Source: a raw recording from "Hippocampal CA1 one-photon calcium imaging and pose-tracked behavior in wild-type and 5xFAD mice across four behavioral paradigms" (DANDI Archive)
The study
An open dataset of 201 sessions from 47 wild-type and 5xFAD mice in three open-field paradigms and a contextual fear task, collected for asking how CA1 cells represent place, movement, objects and context across days, genotypes and treatments.

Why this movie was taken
It is one of many recordings, not chosen for its content. A wild-type female (H36, 8 months) freely explores a 44 x 44 cm arena with four fixed objects, day 1 of 4; no drug is mentioned. Dorsal CA1 is imaged through a GRIN lens; GCaMP6s brightens as calcium rises in neurons. Left: fluorescence. Right: local dF/F above each pixel's 30th percentile, diffuse background subtracted, black 0 to white +52%; field-wide changes show only on the left. The clip lasts 59.43 s from 254 s into the session: 178 frames, 10 raw frames averaged in each, about 0.34 s apart, 2.53 µm per pixel, rigidly motion-corrected. One-photon blur and compression limit detail. Scored object visits: object 1 at 15.1-15.7 s; 2 at 12.6-13.8, 52.1-52.6, 55.3-57.1 s; 3 at 26.2-26.8, 35.0-36.7 s; 4 at 1.7-2.3, 20.4-21.3 s. Rearing: 35.9-36.5 s. Mean speed per 2 s: 1-8 cm/s.

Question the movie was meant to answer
Which spots in the field change brightness, when, and does this relate to the mouse's position, speed or object visits?

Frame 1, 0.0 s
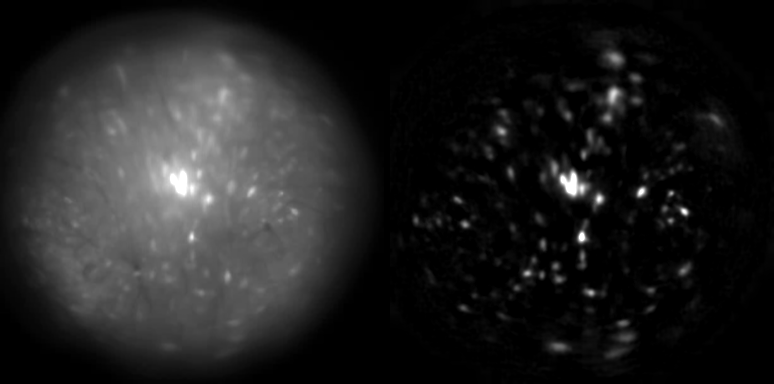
Dorsal CA1 is in a sparsely active state: dozens of spots stand above their own resting level, while most of the field stays near baseline. The spots are probably mainly pyramidal cell bodies, the principal output neurons of CA1, although GCaMP6s signal alone cannot exclude interneurons. The thin dark lines crossing the diffuse glow are probably blood vessels absorbing light above out-of-focus tissue.

When a CA1 neuron fires, especially in a burst, voltage-gated channels admit calcium, which binds GCaMP6s. Fluorescence then rises within tenths of a second and fades over a second or more, so each bright cell reports recent firing rather than single spikes. In other work, entorhinal and CA3 inputs, shaped by local inhibition, make many pyramidal cells fire at particular places, with speed and objects modulating some. The recording asks whether such relations appear here as this wild-type mouse explores four objects.

The strongest signal is a compact central cluster, saturated in dF/F and also bright in raw fluorescence. It probably combines several neighbouring cells whose blurred signals overlap. Single spots nearby and below it are also strongly raised. The mouse is not at a scored object yet (the first visit starts at 1.7 s), so this activity cannot be assigned to object contact.

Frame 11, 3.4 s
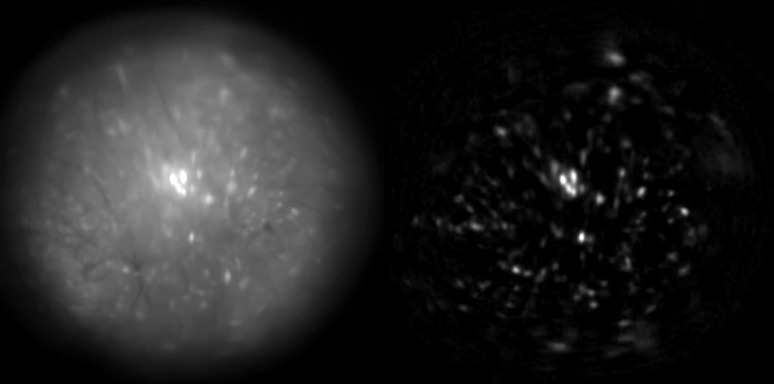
The active set of CA1 cells is turning over: cells that fired before the clip are clearing calcium while others become weakly active. The central cluster dims steadily over about 3 s and separates into at least three spots, supporting the earlier reading of several overlapping cells. Its smooth decline fits pumps and exchangers removing calcium, with slow unbinding from GCaMP6s, and firing too sparse to replace it. The neighbouring single cells fade more slowly, so some may still be firing.

From about 2.4 s, small spots appear or strengthen left and below the cluster, along with a thin streak to its right that could be a process or several cells in line. This follows the start of the object 4 visit (1.7-2.3 s), but one coincidence cannot separate object, place and speed. Vessels also look crisper by 3.4 s, so a slight focus shift may contribute to the many faint gains.

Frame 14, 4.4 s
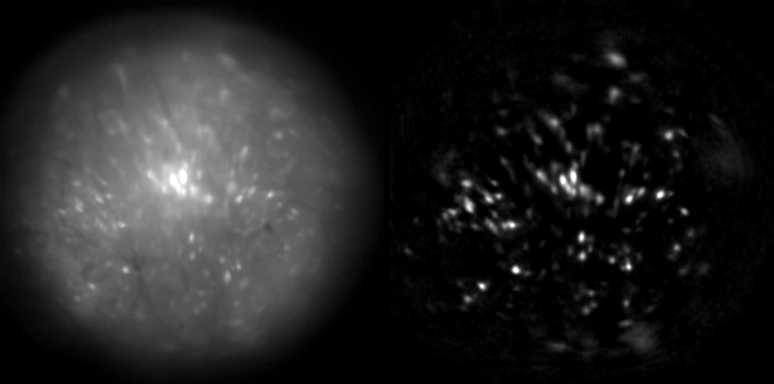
CA1 neurons across the field are being recruited nearly together, the strongest shared rise so far. On the left, a group of formerly faint cells starts to brighten at 3.7 s and climbs steeply to 4.4 s without yet levelling off as a group. Cells to the right of the central cluster, at lower left and below follow nearly the same course, so the number of bright spots about doubles in one second. Onsets differ by half a second or more between cells, so firing probably began over that span rather than in one instant, with slow calcium clearance then holding the signals up.

The recruitment is selective: the single cell below the cluster stays nearly steady, while a spot at upper left fades. Within the cluster, the lower core keeps dimming as its upper-right member rebounds and its flanks brighten. A focus shift alone would not easily explain these opposite changes.

The mouse left object 4 at 2.3 s and the centre zone at 2.6 s, and moves along the wall at about 3-4 cm/s. Object contact is therefore an unlikely trigger, and there is no clear pause. A single sharp-wave ripple, which in other work lasts about 100 ms (PMC3704508), would not cover this spread of onsets, but several close together or a shared response to the new place could.

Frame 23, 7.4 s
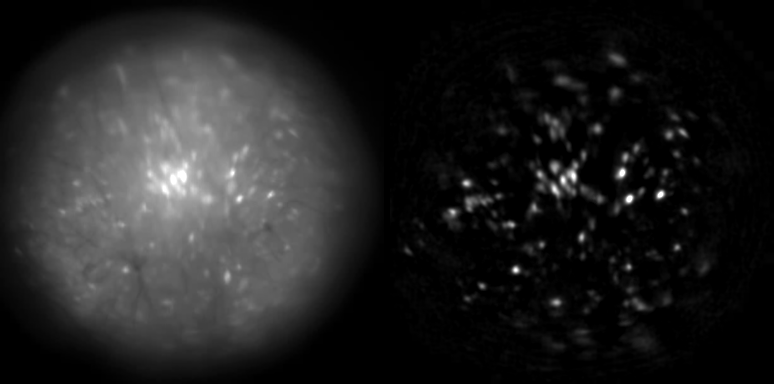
The shared recruitment of CA1 cells reaches its peak and then ebbs. New cells keep joining until about 5.4 s, when roughly three times as many spots are bright as at 3.4 s; from then on calcium clearance outweighs new firing. The late joiners include cells at the lower-left and upper flanks of the central cluster, whose signal rises from 4.4 to 5.7 s. The whole wave of onsets therefore lasted about two seconds, which suggests overlapping drive from place or behaviour more than one brief synchronous burst.

Most of the left group loses signal by 7.4 s, as do the pair below the cluster and a cell at lower left. Two cells at the group's outer edge began with the others but peak a little later, so the group is not a single unit.

Recruitment then becomes sparse. A cell near the bottom of the field builds from 4.7 s, and between 6.7 and 7.4 s one to the right of the cluster brightens sharply. Its neighbour below stays bright, while the isolated cell at lower left fades only slowly.

The mouse is by the wall until 7.3 s with no scored object visit, so contact is not needed for this turnover. Sequential place responses could produce it, but testing that needs the mouse's track.

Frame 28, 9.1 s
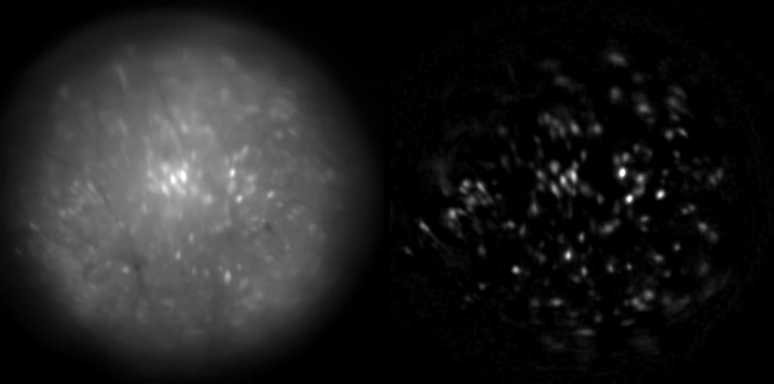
A second, looser wave of CA1 recruitment begins while earlier cells clear calcium. About a dozen scattered cells climb between 7.7 and 9.1 s, yet the total number of bright cells still falls because the first wave is fading faster. One cell below the central cluster goes from barely visible at 7.4 s to about half its later brightness by 8.1 s, pauses, and climbs again from 8.7 s. This stepped rise is slower than GCaMP6s's response to one brief burst, so the cell probably fired at least twice.

A faint elongated spot below and right of the cluster appears after 8.1 s, and cells among the bright trio to its right follow by 8.4-8.7 s. Broader, dimmer patches at upper right are probably out-of-focus cells. The trio's upper member passes its peak near 8.1 s, whereas the cell near the bottom of the field and the isolated one at lower left fade.

A streak at the far left edge sharpens by 9.1 s, but small tissue movement could contribute there. The mouse has been in a corner since 7.3 s and averages only 1 cm/s from 8 s, and the next scored visit is over 3 s away. Neither running nor object contact therefore explains the recruitment; position or a pause might.

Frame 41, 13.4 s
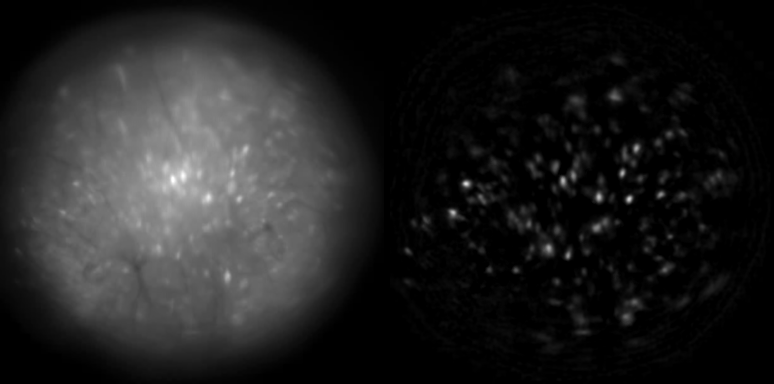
CA1 activity keeps rotating and thins from about 20 bright spots to half that number, until the visit to object 2 (12.6-13.8 s) brings a small new recruitment. The cell below the central cluster peaks near 9.7 s after its stepped rise, then clears calcium to half by about 13 s. The upper member of the right-hand trio also declines, while the cell below it falls more slowly.

Between 9.4 and 10.7 s, two cells at the outer edge of the left group brighten sharply. They are the same two that peaked near 5.4 s, so these cells fired twice about five seconds apart, the second time without most of their neighbours. Cells above the trio join, and one just right of and below the cluster jumps by 10.7 s and peaks near 11.4 s. All precede the scored contact, so touching the object did not start them; the mouse is in or near a corner until 11.8 s.

From 13.1 s, about half a second after contact begins, several cells below the cluster brighten together: two to its lower left, and the elongated spot to its lower right, faint at 8.4 s and now much stronger. This could be object- or place-related firing, though faint rings at the field's edge suggest slight tissue movement, and one visit cannot decide.

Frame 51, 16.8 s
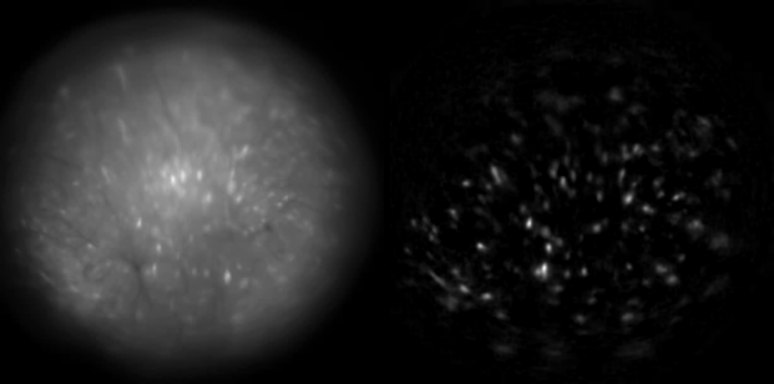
CA1 cells recruited at object 2 reach their peaks, and activity then passes to other small sets as the mouse visits object 1 (15.1-15.7 s). Three cells below the central cluster are bright by 14.1 s. Two started at 13.1-13.4 s and the third by 13.8 s, all within the object 2 visit; they peak at 14.4-14.8 s and lose about a third of their signal by 16.8 s, consistent with bursts followed by calcium clearance. The elongated spot to their upper right follows the same course. They emerge as compact spots from the earlier haze, which favours real firing over tissue movement. Their timing fits contact with the object, or simply being at that place, better than departure, but the mouse also enters the centre zone at 12.8 s.

A cell at lower left brightens at 14.1-14.8 s, before object 1 contact, and cells right of the cluster strengthen around it. By 16.8 s, after the visit, a bright pair below the fading cells and an elongated spot left of the cluster have joined. The streaks at the lower-left edge sharpen together, also in raw fluorescence, so a local focus shift may contribute there. One visit to each object cannot separate object from place.

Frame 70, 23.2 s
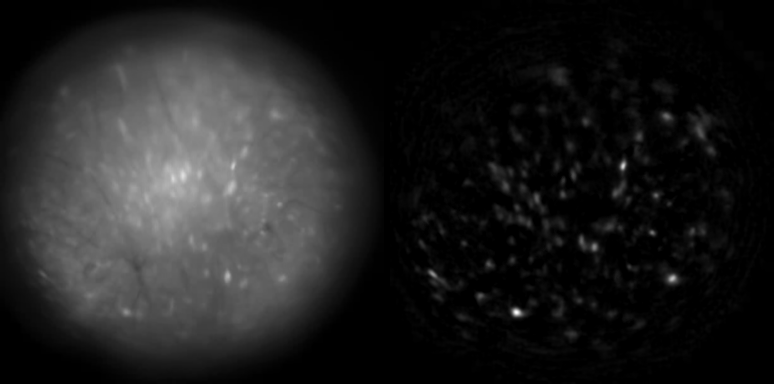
CA1 is at its quietest so far, with activity resting on a few strong, long-lasting cells. The bright pair below the cluster and the elongated spot left of it clear calcium from about 17.5 s and are weak by 20-21 s, fitting firing that was not renewed. A cell right of the cluster brightens by 18.8 s and holds a nearly flat level until about 21.5 s, and one at lower right builds by 20.1 s and persists. Plateaus this long probably need repeated spiking, because other cells here lose half their signal in about 3 s.

Both rose before the object 4 visit (20.4-21.3 s), so contact did not start them; approach, place or speed could have. A cell near the bottom of the field, left of centre, is silent at 20.1 s, first rises at 20.5 s as contact begins, and climbs throughout and after the visit to near saturation by 22.8-23.2 s. Contact, the place itself or departure could each have driven parts of this slow climb, although the mouse also entered the centre zone at 19.8 s.

The curved band below and right of the cluster at 20-21 s, and the haze around the cluster by 23.2 s, may reflect focus shift or vessel movement rather than firing.

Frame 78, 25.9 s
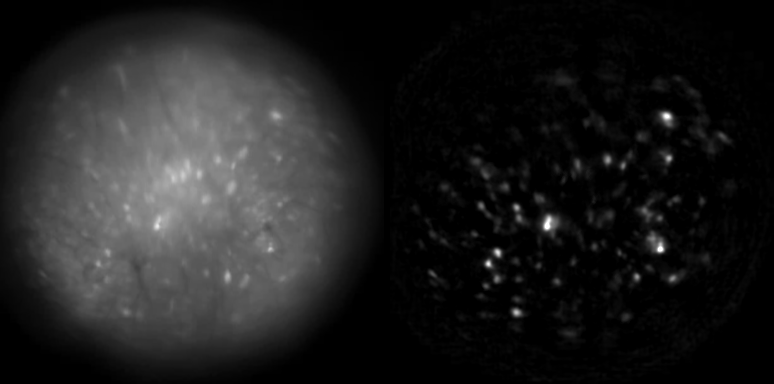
CA1 is recruiting a new, widely scattered set of cells in steps, all before the mouse reaches object 3 (scored from 26.2 s). A cell at upper right builds from 23.2 s to near saturation by 24.5 s and holds there, which probably takes repeated spiking. A cell right of the central cluster is bright by 24.2 s and then slowly fades, fitting one brief burst.

The strongest recruits come later. Below and left of the cluster, a cell appears at 24.8 s and saturates by 25.5 s as a double spot, also bright in raw fluorescence, so two neighbours or a cell and its process may be active. A lower-right cell with hazy neighbours follows by 25.5 s, while lower-left cells join one after another. The cell near the bottom fades meanwhile.

This timing rules out scored contact as the trigger; approach, place or speed remain possible. The haze around the cluster changes abruptly by 24.2 s, supporting a focus shift there.

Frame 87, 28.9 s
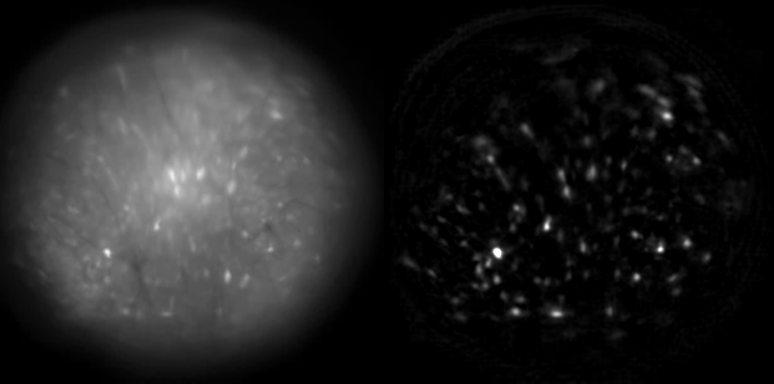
One CA1 cell becomes dominant while many weaker ones join, as the mouse visits and leaves object 3 (26.2-26.8 s). This lower-left cell was already rising before contact; it climbs steadily for about three seconds, is saturated in dF/F by 27.5 s and peaks in raw fluorescence near 28.5 s. So slow a climb probably takes repeated spiking rather than one burst. Its neighbours below fade or stay weak, so adjacent cells are not driven alike.

The double spot below and left of the cluster loses signal from about 26.9 s, and the haze beside the lower-right cell clears too, fitting calcium removal after firing stopped. A cell at the bottom of the field emerges at about 27.5-27.9 s and is bright by 28.9 s, after the visit, so departure or a new position could drive it. Other small cells rise at the same time, and the number of bright spots grows rather than shrinks; the mouse re-entered the centre zone at 26.8 s.

Two elongated spots in the cluster brighten by 28.9 s, but streaks to their left, smeared upper-right patches and edge rings appear as well, so tissue movement or a focus shift may contribute.

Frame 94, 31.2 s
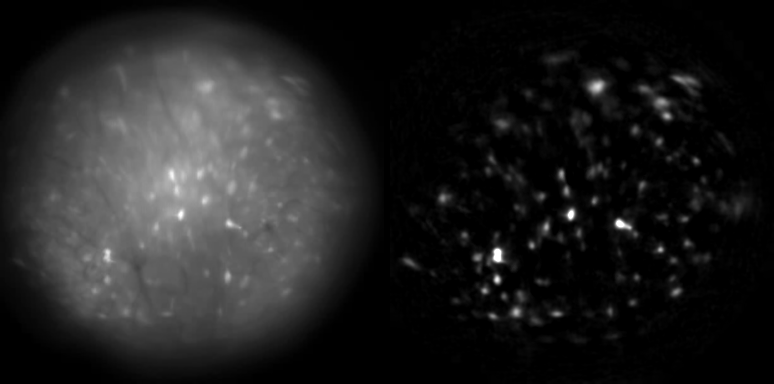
CA1 hands activity to a new, spatially separate set of cells while the mouse is at no scored object. A cell just below the central cluster and another to its lower right start faintly by 29.2-29.5 s, rise most by 30.2 s, are near saturation by about 30.6 s and hold to 31.2 s, also in raw fluorescence. Rising together over more than a second suggests sustained, overlapping firing, as shared place or speed drive could produce. The second cell's tail may be a dendrite, but its far end was already visible at 28.9 s, so a separate neighbour is possible.

The strong lower-left cell looks saturated throughout in dF/F, but its raw signal passed its peak near 28.5 s and has lost about a fifth of the rise, so its firing is already tapering. It becomes a double spot by 30.6 s because an adjacent cell just below jumps between 29.9 and 31.2 s; another below it strengthens too. The bottom cell and the one below and left of the cluster fade as calcium clears.

The edge rings fade while the cluster's two elongated spots persist, which weakens movement as their explanation. The broad upper patch that brightens is probably an out-of-focus cell.

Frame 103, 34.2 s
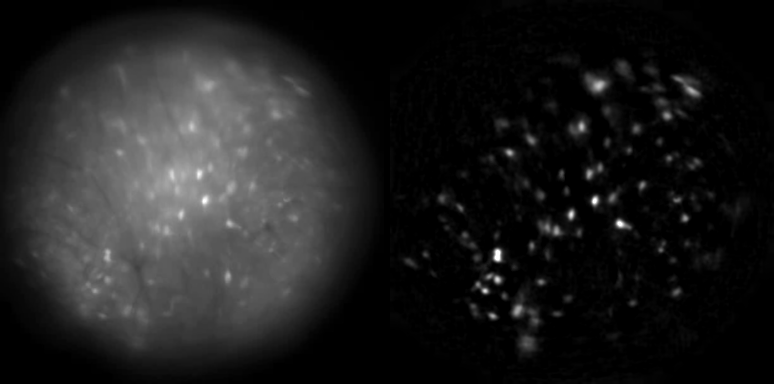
More CA1 cells join around 31-32 s in widely scattered places, and activity then passes between close neighbours. About fifteen spots climb together near 31.2 s, among them small cells below the lower-left pair and several at upper right. The cell just below the cluster slowly clears calcium as its neighbour to the upper right brightens from about 31.2 s, is close to saturation by 32.9 s and stays high to 34.2 s, also in raw fluorescence. The cluster's two elongated spots fade meanwhile, so these close neighbours have different firing schedules.

The lower-left pair still looks saturated in dF/F, but raw fluorescence shows both members declining, the upper since about 28.5 s and the lower since about 31.9 s. Their long brightness therefore fits strong transients clearing slowly, perhaps topped up by a little firing, rather than continuous discharge.

Above the cluster, a compact core emerges within the broad patch by 32.9 s, so a sharper cell probably fires over out-of-focus signal. Two spots above the newly bright cell, and others below and left of the cluster, strengthen by 34.2 s. All this precedes the object 3 visit at 35.0 s, so approach, place or speed could contribute, but contact cannot. The diffuse patch at the bottom may be a deeper cell or a focus shift.

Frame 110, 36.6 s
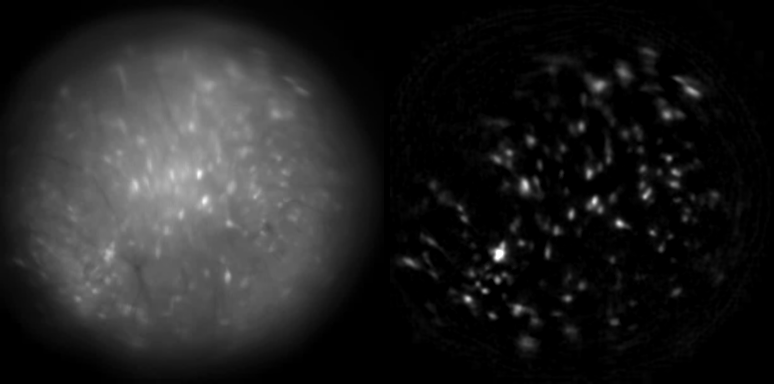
CA1 recruits new cells while the mouse is at object 3 (35.0-36.7 s) and rears (35.9-36.5 s), as earlier activity wanes. Left of the central cluster, a cell stirs within haze from about 34.6 s, creeps up to 35.6 s and makes its main jump at 35.9-36.3 s, also in raw fluorescence. A group right of the cluster appears at 35.6 s and strengthens over the next second. The right-hand group starts after contact and before the scored rear, whereas the left cell's main rise coincides with the rear, so object, place or rearing could contribute.

The lower-left pair broadens at 36.3 s as a third source beside its upper member nearly doubles from 35.6 to 36.6 s. The pair itself rebounds only slightly from its slow decline, so another neighbour has probably joined while small cells below it lose calcium. The tailed cell right of the cluster fades slowly too. An elongated spot below the cluster was already present at 34.6 s, so contact did not start it.

Edge rings, crisper vessels and a thin streak above the cluster strengthen during rearing, so brain movement may contribute to some late gains; the third source begins before the rear, which makes movement a less likely sole cause there.

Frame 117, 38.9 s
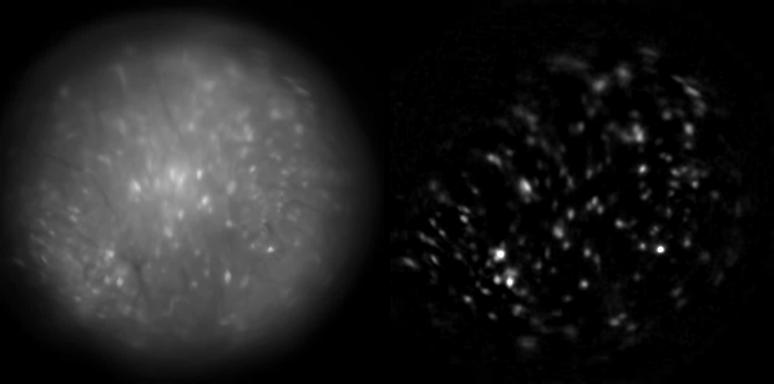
CA1 shows another broad recruitment after the mouse drops from its rear (36.5 s) and leaves object 3 (36.7 s). About a dozen scattered cells climb near 37.6 s and a similar number near 38.6 s, replacing cells that fade, so the overall level of activity hardly changes. A cell low in the field, right of centre, is faint at 36.6 s, peaks by about 37.3-37.6 s and then fades, fitting a brief burst followed by calcium clearance. A lower-right cell is barely visible until 37.6 s, is bright by 38.3 s and still rising at 38.9 s, also in raw fluorescence, so its firing probably began abruptly and continued. Below the lower-left pair, another cell climbs from 37.3 s to near saturation by 38.6 s, while the pair itself narrows and dims.

A cell just below the central cluster and a hazier upper-right group also strengthen by 38.3 s, as the bright cell right of the cluster declines. Departure, new position or speed could drive these recruits, but contact no longer can directly.

The edge rings and thin streak fade after the rear, supporting movement as their cause. The left cell recruited near 36 s not only persists but brightens further from 38.3 s, favouring real firing there.

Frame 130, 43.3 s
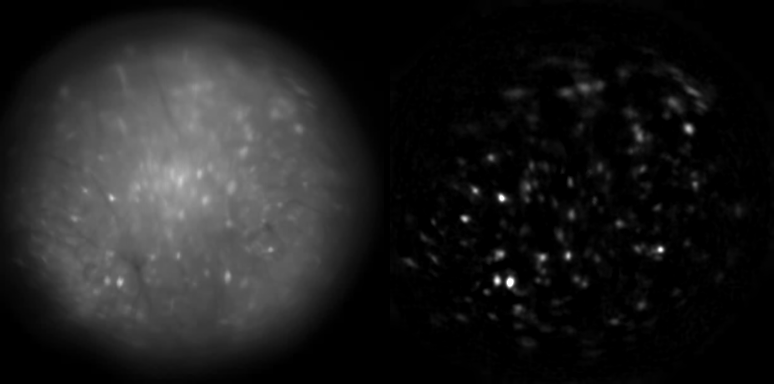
CA1 activity is thinning to a few persistent cells as many weaker ones lose calcium; the number of bright spots falls by about a third after 40 s. The lower-left pair, whose raw signal has declined since about 32 s apart from a small rebound near 36 s, now leaves dF/F saturation too and is dim by 43.3 s. The cell below it stays bright, and that cell's left neighbour strengthens by 40.3 s and then eases, so activity has shifted between close neighbours. The cell left of the central cluster recruited near 36 s also fades.

New recruits are few and staggered. One far to the left and another at upper right brighten by 40.3 s. A cell between the left group and the cluster appears at 41.0 s, nears saturation by 42.0 s and holds, also in raw fluorescence, which suggests continued firing. A small cell below the cluster emerges at 43.0-43.3 s; it is the one that fired near 8-10 s and has been silent for some 20 s, so the same cell can rejoin.

The mouse is at no scored object, moving at only 1-2 cm/s, and is in the centre zone from 39.6 s, so place could drive these cells. The widespread dimming could reflect weaker shared drive, but crisper vessels on the left suggest that a focus shift contributes.

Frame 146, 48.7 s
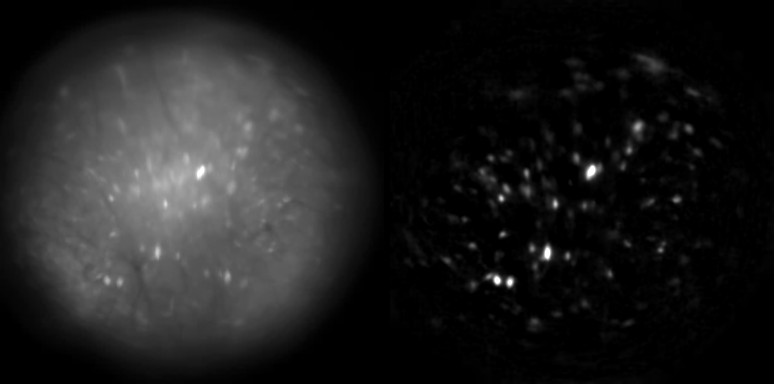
CA1 activity shifts onto two strongly firing cells, recruited in sequence while the mouse is at no scored object. Upper right of the central cluster, a small cell brightens by 44.3 s. By 46.0 s its larger neighbour is saturated, also in raw fluorescence, and another cell joins to its upper left. The large cell stays saturated to 48.7 s, which probably requires repeated spiking, so these adjacent cells do not share one onset.

Below the cluster, a second strong cell stands out beside a weaker spot by 47.0 s and keeps building to saturation. The small cell just to its right peaks around 44-45 s and then clears calcium. The cell between the left group and the cluster also fades after 46 s. In the persistent lower-left pair, the left member strengthens as the right weakens slightly.

Several small cells left of the cluster brighten between 47.7 and 48.7 s. The object 2 visit is over 3 s away, so place or speed are likelier drives than contact.

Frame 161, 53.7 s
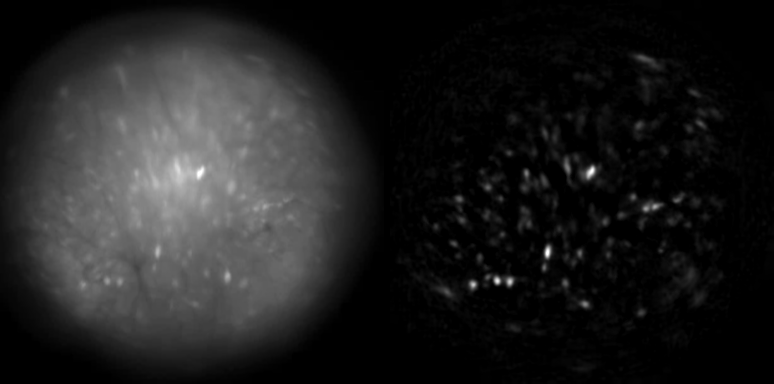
CA1 recruits two kinds of cells around the object 2 visit (52.1-52.6 s), some just before contact and some with it, while its two strongest cells slowly wane. Right of the central cluster, a line of elongated spots is weak at 51.4 s, bright by 52.0 s and dimmer again by 53.7 s, also in raw fluorescence. They may be several cells in a row or a cell with its process. Because they were already bright as contact began, approach, place or speed is a likelier trigger than touch.

A cell left of the long-active lower-left pair instead jumps from faint between 52.0 and 52.4 s, as contact begins, and is bright by 53.1 s. Below the cluster, at least three cells that lit up during the first object 2 visit (12.6-13.8 s) brighten again by 52.7-53.1 s, weakly but after staying near baseline for many seconds. That is the first hint that returning to this object or place re-engages the same cells.

A cell low in the field builds from 48.7 s, peaks near 50.4 s and then fades, fitting a short episode followed by calcium clearance. The cluster's left haze swells by 51.0 s, then breaks into faint streaks. With the diffuse lower-right patch at 53.7 s, this suggests that tissue movement or a focus shift contributes to the weaker changes.

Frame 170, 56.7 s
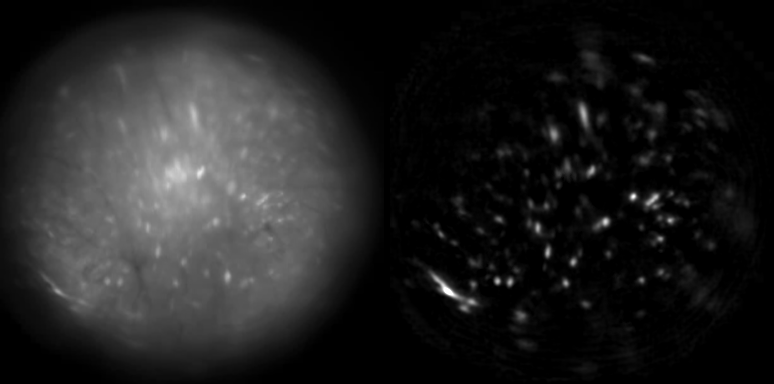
CA1 recruits cells in two waves around the object 2 visit (55.3-57.1 s), while the two previously strongest cells keep clearing calcium. In the first wave, a compact cell right of the central cluster climbs from before 54.4 s, is very bright by 55.1 s and stays high to 56.7 s; its rise over two seconds probably takes repeated firing. It rose before scored contact, so approach, place or speed is likelier than touch.

The second wave arises between 55.7 and 56.4 s, about half a second after contact began: cells below and to the lower right of the cluster brighten almost together, as do two elongated spots above it, also in raw fluorescence. Several of the cells below and to the lower right also rose on both earlier object 2 visits, from 13.1 s and weakly from 52.7 s, and were quiet for most of the time between. Their repeated return favours a response to this object or its place over chance, although the response varies in size and the elongated spots above did not take part before.

The long streak at the lower-left edge saturates by 55.1 s and persists. It may be an active process or cells smeared by the lens, though focus shift could contribute. Edge rings and hazy patches at 56.4 s suggest movement behind some weaker late gains.

